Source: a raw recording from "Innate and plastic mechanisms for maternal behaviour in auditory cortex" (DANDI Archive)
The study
The authors image calcium in excitatory or inhibitory neurons of the auditory cortex of female mice while playing pure tones, recorded pup distress calls, or calls morphed to be faster or slower. They compare pup-naive virgins, virgins co-housed with a mother and litter, and maternal females.

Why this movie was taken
It is one of many recordings, collected to measure responses to calls with different intervals between syllables. This pup-naive virgin was never co-housed; she is a control for hearing calls under the microscope on three consecutive days, and this is day 1. One grey panel shows in vivo two-photon imaging of a calcium indicator (type not recorded) in excitatory neurons; a cell brightens as calcium rises with firing. Tempo-morphed pup calls were played, but sound times are not stored. The file label includes 71b, listed as a prototypical call; its other numbers are unexplained. The clip is an excerpt (raw frames 718-951 of 1620), 58.62 s at about 0.26 s per frame. A 5-frame running mean (1.3 s) and slight smoothing blur fast changes; fine flicker is photon noise. Contrast is fixed; motion and bleaching are uncorrected. Scale and orientation are unknown.

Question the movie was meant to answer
Do excitatory neurons in a naive virgin's auditory cortex change brightness while morphed pup calls are played, and if so which cells and when?

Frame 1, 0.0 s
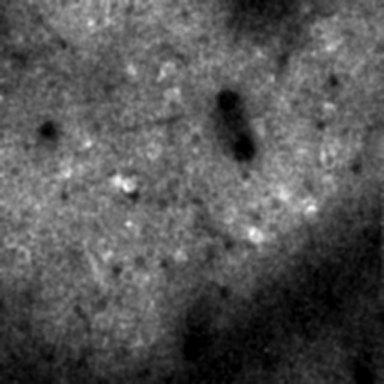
Excitatory neurons of the auditory cortex sit here in a dense mesh of their own dendrites and axons, all carrying a calcium indicator. When thalamic and cortical input drives such a neuron to spike, voltage-gated channels admit calcium, the indicator brightens within a fraction of a second, and the signal fades over about a second as calcium is pumped out. Pup distress calls are trains of syllables, and the experiment asks which cells follow that rhythm when its tempo is altered, in a virgin for whom the calls have no learned meaning.

At this moment most somata barely stand out from the glowing neuropil, which fits the sparse firing known from superficial auditory cortex. A few show faint rings, as expected when the indicator is kept out of the nucleus. A close pair and several cells bordering the large shadowed region are brighter, but one frame cannot separate recent firing from high expression or, in filled cells, poor indicator health. Blood vessels exclude the indicator: the dark elongated profile is probably a vessel crossing the plane, and the broad dark band probably lies beneath a surface vessel that absorbs light, so neurons there are hard to read.

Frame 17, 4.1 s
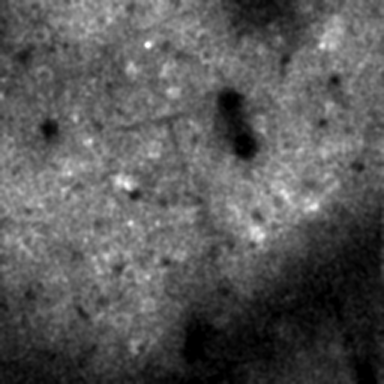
One excitatory neuron, the left member of the close pair, very probably fired a burst: its soma brightened sharply by 0.5 to 0.8 s, stayed high at 1.3 s, was fading by 2.0 s and by 2.6 s had dropped below the level it had at the start of the clip. That rise and fall fits calcium entering through voltage-gated channels and then being cleared, though the running mean stretches the peak and hides single spikes. Because it settles lower than it began, the cell was probably already loaded with calcium from earlier firing when the clip opened. Short spikes of signal and a thin curved process radiate from the soma only at the peak, so its neurites probably filled with calcium too. The cell is active and can recover, which argues against its brightness being only poor indicator health. Its touching partner and most other somata did not follow, so the firing looks cell-specific. Without sound times, it could be a call response or spontaneous.

A modest second brightening of the pair from about 3.6 s involves both members while the tissue slides sideways, so refocusing explains it better than a new burst. A spot smaller than a soma lights up by 3.3 s, during the same slide, and persists at 4.1 s. It may be an active dendrite or small process, or may only have been brought into view.

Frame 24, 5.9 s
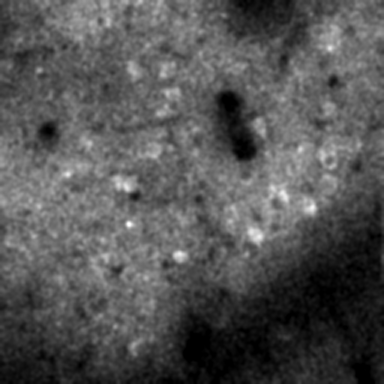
Three excitatory neurons probably fired almost together, a hint of shared input. One, between the close pair and the shadowed region, begins to brighten by 4.4 s, is brightest around 5.1 to 5.4 s and is only partly dimmed at 5.9 s. A soma near the opposite margin of the lit field and another near the corner beyond the vessel start at about 4.1 s, also peak at 5.1 s, and are well into their decline by 5.9 s. The corner cell shows the largest rise of the three, roughly doubling over its surroundings, so its burst is as convincing as the others. Most somata, including the close pair, show no comparable jump.

The neuropil brightens as well, by about 7% across the field at 4.6 to 5.1 s, which would fit many axons and dendrites active at once. A common sound-driven input could explain this, but so could spontaneous or movement-related activity.

The reading is weakened because the tissue moved most just then: the field slid sideways from about 3 s, was farthest displaced near 4.4 s, and returned by 6 s. The small bright spot seen at 4.1 s fades over that return. Two ringed somata beyond the vessel become clear from 5.4 s as the capillary's side branch fades. Cytoplasm sharpening around a dark nucleus fits a small depth shift better than new firing, and that shift may also add to the other changes.

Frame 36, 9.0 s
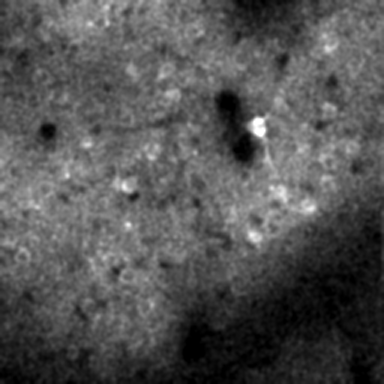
The excitatory neuron pressed against the elongated vessel has just fired a strong burst, the clearest event so far. Its soma was dim but in plane through 8.4 s, then became one of the brightest cells by 9.0 s, while the vessel edge and neighbouring somata barely changed, so a depth shift cannot explain it. A thin process leading away from the soma, and a shorter stub on the opposite side, light up with it. These are probably dendrites, where back-propagating spikes open calcium channels, although synaptic input could add calcium there. No other soma clearly joins in, so this looks like one cell's burst rather than a population response. Whether a call drove it is unknown.

The neuron that was still bright at 5.9 s faded into the neuropil by about 7.4 s, consistent with calcium clearance. Ringed somata gradually appearing near the left side and lower down, with capillary segments changing too, suggest slow depth drift rather than firing.

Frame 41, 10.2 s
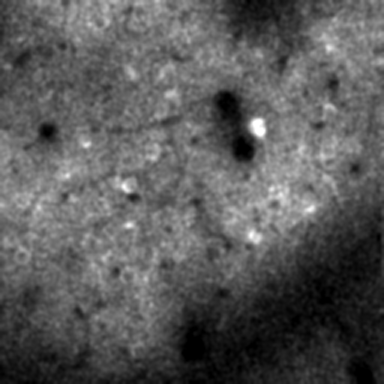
The vessel-side neuron now carries its calcium load through its peak and begins to recover. The soma fills out and is largest at 9.7 s, when its dendrite is seen to fork. The bright part of the soma then shrinks to about half its area by 10.2 s, although it is still the brightest cell. The process below it stays bright through 9.7 s, is faint at 10.0 s and is lost in the neuropil by 10.2 s. A fainter process on the opposite side follows a similar course.

The dendrites therefore disappear first, but that does not show that they clear calcium first. Soma and dendrite start to decline together after 9.7 s; the soma's peak is hidden by display clipping, and a thin process that is only a little brighter than the neuropil sinks into it sooner even at the same rate of clearance. Thin dendrites can clear calcium faster because they have more membrane per volume, but the loss here, within half a second of smoothed recording, is so abrupt that a small refocusing may contribute. The clipping and the running mean also prevent telling one burst from continued firing.

The close pair and most other somata show no matching rise, so this still looks like single-cell activity, with its link to a call unknown.

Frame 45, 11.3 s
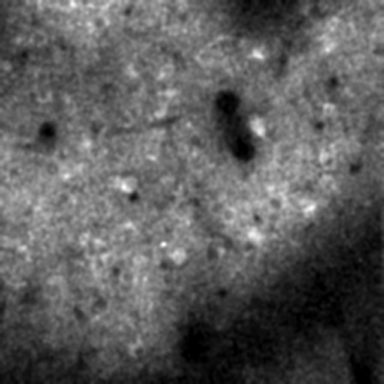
The neuropil around and beyond these cells brightens together, the broadest event so far: from about 10.0 s the mesh of dendrites and axons rises across the field to roughly 10% above its usual level at 10.8 to 11.0 s and is falling again by 11.3 s. The field does not slide sideways, and the pattern of vessels and cells stays as similar to its neighbours in time as usual, so calcium entering many fine processes at once explains the rise better than movement. In visual cortex, such neuropil signals pool axons and dendrites of many cells and respond more reliably to stimuli than single somata do (PMC5519560). A call could therefore produce this, but so could arousal or spontaneous network activity.

Two cells join as it peaks. The soma between the close pair and the shadowed region that fired near 5 s starts to brighten again at 11.0 to 11.3 s. A punctum beside it, much smaller than a soma, leads by nearly a second, rising from 10.2 s, so it is not simply following that soma's spikes. Above the vessel, a compact spot and a thin curved process appear together at 11.0 s. The cells near the corner and the opposite margin that fired near 5 s brighten slightly too. The close pair shows no clear burst.

Meanwhile the vessel-side neuron clears its calcium. Its soma dims steadily from 10.5 s and by 11.3 s is only moderately brighter than the neuropil, which favours a discrete burst over sustained firing, although the decay includes the indicator's own slow release of calcium and the running mean.

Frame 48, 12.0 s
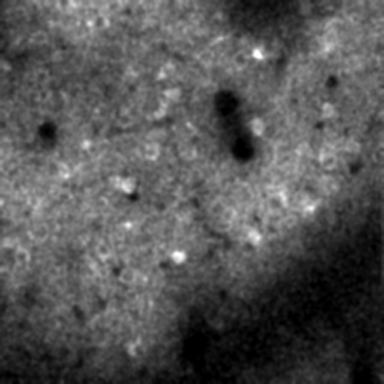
The excitatory neuron between the close pair and the shadowed region very probably fires its second burst, about 7 s after the first. Its soma brightens step by step from 11.3 s to a peak at 12.0 s, at the same place, with about the same shape and strength as near 5 s, so it is almost certainly the same cell. It rises just after the neuropil crest, and the neuropil is already back near its usual level by 12.0 s, as if a shared input had carried this cell past threshold.

The small punctum beside it fades almost completely while the soma is still rising. The two do not behave like one cell and its process sharing a calcium rise; the punctum may belong to another cell, perhaps an axonal swelling.

The compact spot above the vessel reaches its peak in the same step, and the brightest stretch of the thin curved process peaks with it at 12.0 s. Their matching course suggests a small or partly sectioned neuron with its neurite.

Ringed somata sharpening around dark nuclei to one side of the close pair, as the capillary fades, fit a slight depth change that may distort these signals without explaining them. The vessel-side neuron keeps dimming and now looks faintly ringed, consistent with calcium nearing rest. The close pair stays steady, so only part of the population takes part, and its link to a call is unknown.

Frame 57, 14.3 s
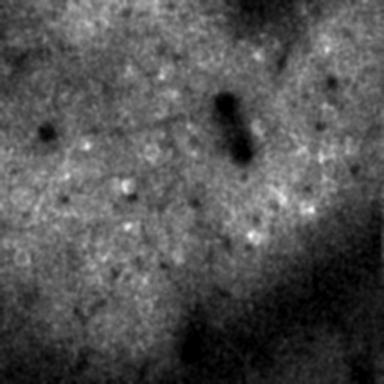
Two neurons now lose their signal almost together, as expected if each had fired a short burst and was clearing calcium. The soma between the close pair and the shadowed region stays bright at 12.3 s, drops by 12.8 s, is a pale disc from 13.3 s and is near its resting level by 14.3 s. That course repeats its decline after 5 s. The compact spot above the vessel dims over the same interval, and the curved process beside it fades in step.

The neuropil has already fallen slightly below its usual level by 13 s, so the wave that accompanied these bursts has passed. Similar timing in the two cells and the neuropil hints at shared input. A small depth change could add to the fading, since capillary segments sharpen from 12.8 s and the vessel's middle darkens, but the tissue does not shift enough to make it the main cause.

The vessel-side neuron continues toward rest as a faint ring. A thin horizontal process, probably a neurite, emerges around 13.3 to 13.6 s and is weaker by 14.3 s; movement through the plane explains this as well as activity does. Several somata near the shadowed region remain bright, while most others show no clear burst, so a call response remains unproven.

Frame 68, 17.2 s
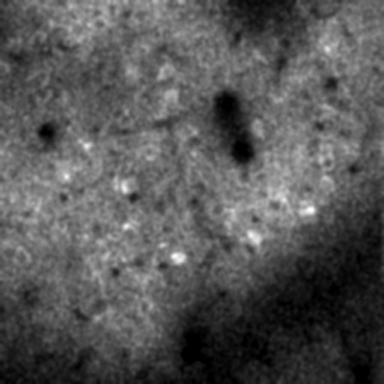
The excitatory neuron between the close pair and the shadowed region has very probably just begun its third burst. Its soma is only a faint patch through 16.6 s, begins to rise at 16.9 s and is one of the brightest cells by 17.2 s. Capillaries and neighbouring somata change little over that step, so calcium entering during spikes explains the jump better than a depth shift. The soma occupies the same place as in the bursts that began near 4.4 and 11 s, so the cell is almost certainly the same, now firing about every 6 s.

The tiny punctum close to it lights up again too, already clear at 16.9 s when the soma has barely risen. It also led this soma near 11 s, so it need not be filled by the soma's own spikes; it could be a dendrite receiving input first, or an axonal swelling of another cell that is active at the same times. The neuropil around the cell starts to brighten as well, while neuropil farther away changes little, a hint of local shared input.

Slow drift shaped the preceding seconds: the capillary and its descending branch sharpen from about 15.9 s, while a pale soma beside them emerges by 16.1 s, more likely entering focus than firing. The close pair shows only modest changes and the vessel-side neuron stays dim. The new burst could be call-driven or spontaneous.

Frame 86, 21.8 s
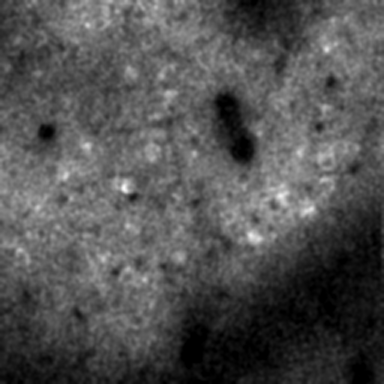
The excitatory neuron that began firing at 17 s completes its third burst and clears its calcium. Its soma is brightest near 17.9 s, strong enough to saturate the display, is still high at 19.5 s, then drops to a pale disc by 20.2 s. That disc remains at 21.8 s, so the cell is still in the plane and calcium clearance explains the fade better than drift. The slow early decline may mean spiking continued past the peak, though clipping and the running mean hide this.

Neuropil near this cell rises about 10% from before the burst to 17.7 s, and only about 3% in distant parts of the field. A gain or focus change of the whole image would not be so local, so a cluster of processes around the cell was probably active with it.

The tiny spot beside it peaks with the soma at 17.9 s but is nearly gone by 18.9 s. It could be one of the cell's dendrites clearing faster, yet near 11 s it was already fading while this soma rose, so a process of another cell is at least as likely.

A separate punctum below the close pair persists until about 21.0 s on its own course, so it probably belongs to another cell. Ringed somata sharpening and the vessel's middle darkening fit slow drift. No other soma shows a matching burst, so somatic firing remains sparse and its link to calls unknown.

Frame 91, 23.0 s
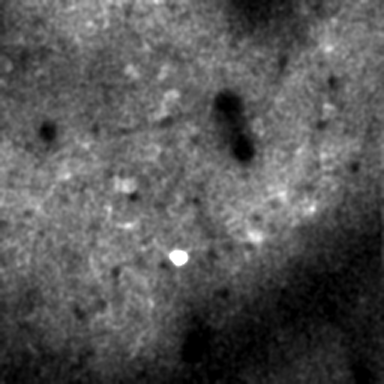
The same excitatory neuron very probably bursts for the fourth time, after its calcium had largely cleared. Its soma was still a pale disc at 21.8 s, brightens at 22.0 s and saturates the display by 22.3 s, before most of the tissue shift, so calcium entry during spiking explains the jump better than a focus change. It stays saturated to 23.0 s; clipping and the running mean cannot separate continued firing from slow decay. Its bursts began near 4.4, 11.0, 16.9 and 22.0 s, at intervals of about 5 to 7 s. Such loose regularity could mean a repeating sound it prefers, or simply a more excitable neuron or a slow network rhythm.

The tiny punctum beside the soma stays dark this time although the soma is at least as bright as at 17.9 s. That argues against it being a dendrite filled by this cell's spikes, unless the slight change in depth has hidden it. Neuropil around the cell again rises a few percent.

From 22.5 s, the capillary sharpens, the vessel's middle pales and ringed somata to one side of it lose their outlines, so depth has changed slightly. This probably also explains the close pair evening out. A short streak below the pair, probably a neurite, strengthens from 22.0 s and could be active or entering focus. No other soma clearly joins the burst.

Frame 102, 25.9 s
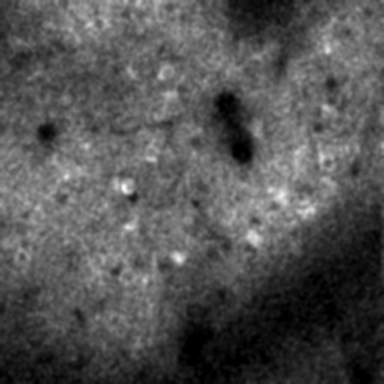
The repeatedly bursting excitatory neuron is clearing its fourth calcium load. Its soma still saturates the display at 23.6 s, but the clipped area contracts from 24.1 s, then the soma dims quickly through 25.3 s to only moderately bright at 25.9 s. The shrinking clipped area suggests calcium was already falling while the display still hid it, with pumps and exchangers outpacing entry. The saturated phase lasts about 2.5 s, longer than one smoothed spike should produce, so a train of spikes is likely; this is also the longest of its bursts so far. Having recovered each time and fired again, this cell looks excitable rather than unhealthy.

Slow depth drift probably adds to the late fade: a soma between the close pair and the vessel sharpens into a ring by 24.6 s, then shrinks to a partial cap by 25.9 s, as if passing through the plane. The pair's right member likewise gains a dark nucleus and a bright rim, so refocusing explains its change better than firing. No other soma bursts clearly, and any link to calls remains unknown.

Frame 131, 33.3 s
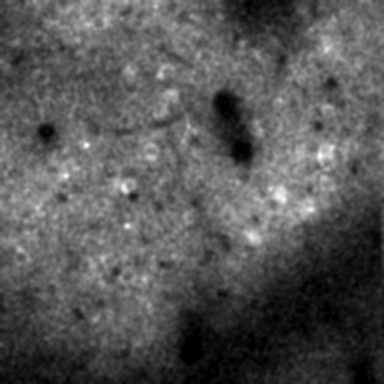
The repeatedly bursting excitatory neuron has returned to rest: its soma was still moderately bright at 25.9 s, merges into the neuropil by 27.1 s and stays there through 33.3 s. Four bursts came 5 to 7 s apart, but a fifth would have been due near 28 s and does not appear, so either the drive has changed or the cell has become less responsive. It does not rule out a call response, since calls need not repeat evenly.

Activity instead appears beyond the vessel. Between about 29.2 and 30.9 s, two puncta and a soma-sized patch there brighten and fade together, and the surrounding neuropil rises about 6% while the rest of the field stays flat. The rise is so local that a cluster of active processes, perhaps with one cell, explains it better than a change in the whole image, although a local refocusing cannot be excluded.

Two other neurons probably begin to fire at 33.0 to 33.3 s. On the far side of the vessel, a soma beside or overlapping a ringed cell brightens clearly while the vessel changes little. A soma bordering the shadowed region rises at the same moment, above the range it has kept since the start. Calcium entry is plausible in both, and their shared onset hints at common input.

The partial cap between the close pair and vessel becomes a ring again, fades at 29.7 s and returns, so depth is probably wobbling rather than drifting one way. The vessel-side neuron shows only a resting ring.

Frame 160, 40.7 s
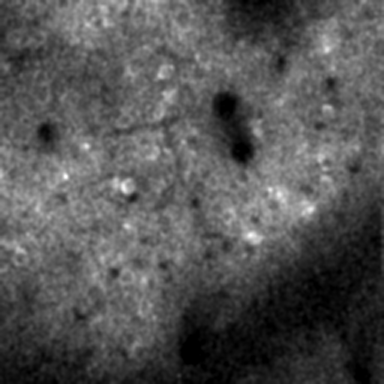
Two excitatory neurons very probably fire together while the neuropil brightens across the whole field, the clearest sign of shared input since 11 s. The soma bordering the shadowed region saturates the display from about 33.8 to 34.8 s and falls back to a patchy, modest glow by 35.8 s. A short process extending toward the shadow lights up only at the peak, as expected if spikes also admit calcium into a dendrite. The soma on the far side of the vessel peaks at 34.3 s and is fading by 34.6 s. The neuropil rises about 7% to its own crest near 34 s and falls back by 35 s. The vessel and the pattern of neighbouring somata change little, so a focus shift is unlikely. A call, arousal or ongoing cortical activity could drive such a wave; most somata still do not join.

Smaller events follow. The compact spot above the vessel brightens modestly at 36.1 to 37.1 s, with the vessel-side neuron at rest, so the two can be active separately. A second field-wide neuropil rise, about 6%, crests at 38.4 s. A soma beside the capillary and the outlying neuron that fired near 5 s brighten weakly just after it. The neuron that burst repeatedly up to 22 s stays silent through both waves, so it does not answer every one.

Neither strong burst clearly repeats by 40.7 s. A ringed soma blurring below the capillary as its branch sharpens fits depth wobble.

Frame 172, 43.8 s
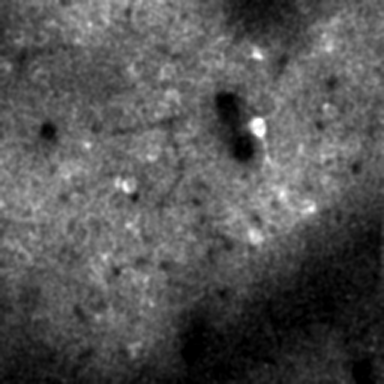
The excitatory neuron pressed against the elongated vessel bursts again, about 35 s after its first strong burst. Its soma rests as a faint, in-plane ring through 43.3 s, shows a bright ring at 43.5 s, then saturates the display by 43.8 s as the dark nucleus fills in. The process below it lights up along the vessel edge, with a fainter one on the opposite side. Their return with the soma strengthens the earlier view that these are its dendrites, probably loaded with calcium by back-propagating spikes.

The compact spot above the vessel brightens in the same step, and the thin curved process beside it starts to appear with it, as it did near 12 s. The spot lies where it did then and during its weaker event near 37 s, when the vessel-side neuron was silent, so it is probably a separate small or partly sectioned neuron with its own neurite. Here the two cells start together, which could reflect shared input.

The field also slides slightly at this moment and ringed somata sharpen nearby, so depth changed a little, but two cells and three processes brightening this strongly cannot be put down to that alone. The neuropil shows no matching wave and most cells stay quiet. A repeated call could drive this pairing, but so could spontaneous activity.

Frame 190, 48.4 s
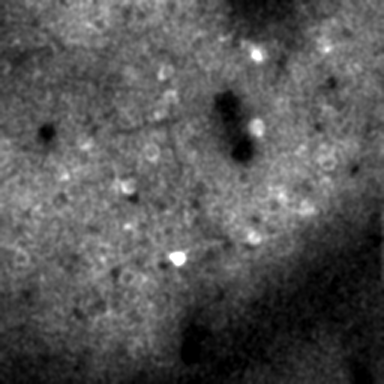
The neuron between the close pair and the shadowed region now very probably fires its fifth burst, after about 26 s of silence. Its soma is lost in the neuropil through 47.1 s, emerges by 47.9 s and saturates the display by 48.1 to 48.4 s. It sits where the earlier four bursts occurred, so it is almost certainly the same cell, and its firing is irregular over the longer run. Nearby capillaries and somata change little, so calcium entry explains the jump better than refocusing. A faint process toward the shadowed region appears with it, probably a dendrite.

The vessel-side neuron peaks near 44.5 s, when its dendrite visibly forks, and soma and dendrite then decline together to about 45.8 s. The soma brightens a second time between 46.3 and 47.1 s while the vessel edge stays unchanged, so it probably received a further, smaller volley of spikes. That renewed entry, rather than slower clearance, is why the soma is still very bright at 46.8 s when its dendrite is only a faint line. It then dims to a moderate level by 48.4 s.

The compact spot above the vessel also pulses: it dims to a low at 46.3 s, climbs back to a peak near 47.6 to 47.9 s, and the curved process beside it fades and returns in step. It is probably a separate neuron firing repeatedly. Depth wobble still sharpens several ringed somata. Firing remains sparse, with no established link to calls.

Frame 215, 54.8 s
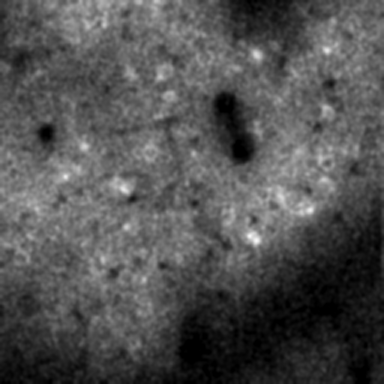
The excitatory neuron that fired at 48 s completes its burst and clears its calcium. Its soma still saturates the display at 49.4 s, contracts to a small bright core by 50.4 s, is a pale disc at 51.7 s and has merged into the neuropil by 53.8 s. Its faint process is already lost at 49.4 s, while the soma is near its brightest, but a dark capillary-like line appears along the same path, so refocusing may have hidden it.

The vessel-side neuron also finishes recovering, fading almost to its resting level by 51.7 s.

The compact spot above the vessel keeps firing in pulses. It dips and peaks again near 49.7 and 52.2 s, about every 2 s, before dimming to 54.8 s. The curved process beside it fades and brightens at the same times, which a single slow clearance or a structure merely held in focus would not produce. Its roughly 9 s of brightness is therefore probably a series of bursts in one small or partly sectioned cell with its neurite. Its independent course weakens the idea of one shared call response.

A punctum beyond this cell, toward the field's corner, lights up only from about 48.9 to 50.2 s and vanishes by 50.7 s, overlapping the strong somatic burst; it is probably an active dendrite or axonal swelling.

A ringed soma appearing near the shadowed region at 53.8 s fits depth wobble. No new strong somatic burst is evident elsewhere, so firing remains sparse.

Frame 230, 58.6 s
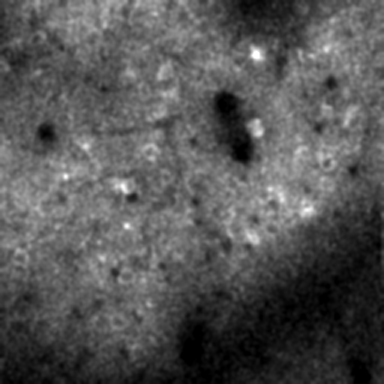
Two excitatory neurons very probably fire again, one after the other. The compact spot above the vessel, dim at 55.3 s, saturates the display by 56.1 s and shrinks from 57.3 s, as calcium enters and is then cleared. The thin curved process beside it returns at once, peaks near 56.6 s and is largely lost by 57.6 s. It has brightened with almost every pulse of this spot since 11 s, so it is very probably that cell's neurite.

The vessel-side neuron follows, rising from 56.8 s, peaking near 57.9 s and starting to dim by 58.6 s. The process below it shows only as a faint line and its soma is less bright than before, so this burst is probably weaker. Its bursts, beginning near 9, 43.5 and 57 s, are irregular, and the spot has lagged, matched and led it and has also fired without it, which favours separate cells over one regular shared drive.

In the last half second an elongated patch beyond the vessel brightens; it could be a cell starting to fire or one entering focus, and the clip ends before it can be judged.

Ringed somata still change with depth, while most cells show no burst and the neuropil stays near its usual level. Over this clip, a few neurons fire sparsely and repeatedly, sometimes on the crest of a neuropil wave; without sound times, call responses cannot be separated from spontaneous activity.

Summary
Excitatory neurons in this auditory cortex fire sparsely, on top of slower waves of calcium in the neuropil they share. Spikes open voltage-gated channels, calcium enters and the indicator brightens; the signal then fades as pumps and exchangers remove calcium. Over 58.6 s, a few cells very probably burst while most somata stayed near the neuropil level. The left member of the close pair fired near 1 s. The soma between the close pair and the shadowed region burst five times, peaking near 5, 12, 18, 23 and 49 s: four bursts 5 to 7 s apart, then a silence of about 26 s. Two outlying cells fired with it near 5 s. The neuron pressed against the vessel burst near 9 s, near 44 s with a second rise near 47 s, and more weakly near 58 s. A neuron bordering the shadow and another across the vessel fired together near 34 s. The compact spot above the vessel, probably a small or partly sectioned cell, was bright near 12 s, weakly near 37 s, in pulses from 44 to 53 s, and from 56 s. The neuropil rose by about 6 to 10% across the field near 5, 11, 34 and 38 s, and more locally near 18 and 30 s. Depth wobble made ringed somata come and go, and the tissue moved most near 4 to 5 s, so weaker events and the 5 s wave remain uncertain.

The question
The movie answers this partly. Some excitatory neurons do change brightness: the vessel-side soma is faint at 0.0, 21.8 and 40.7 s but bright at 10.2 and 58.6 s, and the spot above the vessel is bright at 12.0, 48.4 and 58.6 s but not at 0.0 or 21.8 s. Most somata showed no clear burst, which fits recordings in awake rats where a sound drives high firing in fewer than 5% of auditory cortical neurons at any instant (PMC2214813). The neuropil also changed as a whole, so there is population-level activity as well as single-cell bursts. Whether morphed calls drove any of this cannot be answered, because sound times are missing. Nor can this one recording show any effect of call tempo or maternal experience.

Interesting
1. The neuron between the close pair and the shadow burst close to a neuropil rise each time, and at each burst the neuropil near it rose more than neuropil far away. That could be shared call-driven or ongoing input reaching a local cluster. It stayed silent during the waves near 34 and 38 s, so the link is loose. The waves were not more regular than chance, and two other recordings of this mouse with morphed calls showed similar waves of 4 to 8% at irregular times. I have low to moderate confidence. Aligning the full recording to sound times and to the animal's movements would test it.

2. The compact spot and a thin curved process beside it brightened and dimmed together, in pulses about 2 to 3 s apart from 44 to 53 s. I am fairly sure they are one cell and its neurite, firing repeatedly rather than clearing calcium slowly. It often fired within about 2 s of the vessel-side neuron, but it was active so often that chance could explain this. A depth stack would identify the cell, and electrical recording would count its spikes.

3. The vessel-side neuron's dendrites vanish from view before its soma, near 10 and 46 s. This is not evidence of faster dendritic clearance: the soma is clipped, both begin to decline together, and near 47 s the soma received fresh calcium. Unclipped raw data, with faster volumetric imaging and a structural marker, would show whether thin dendrites really recover first.

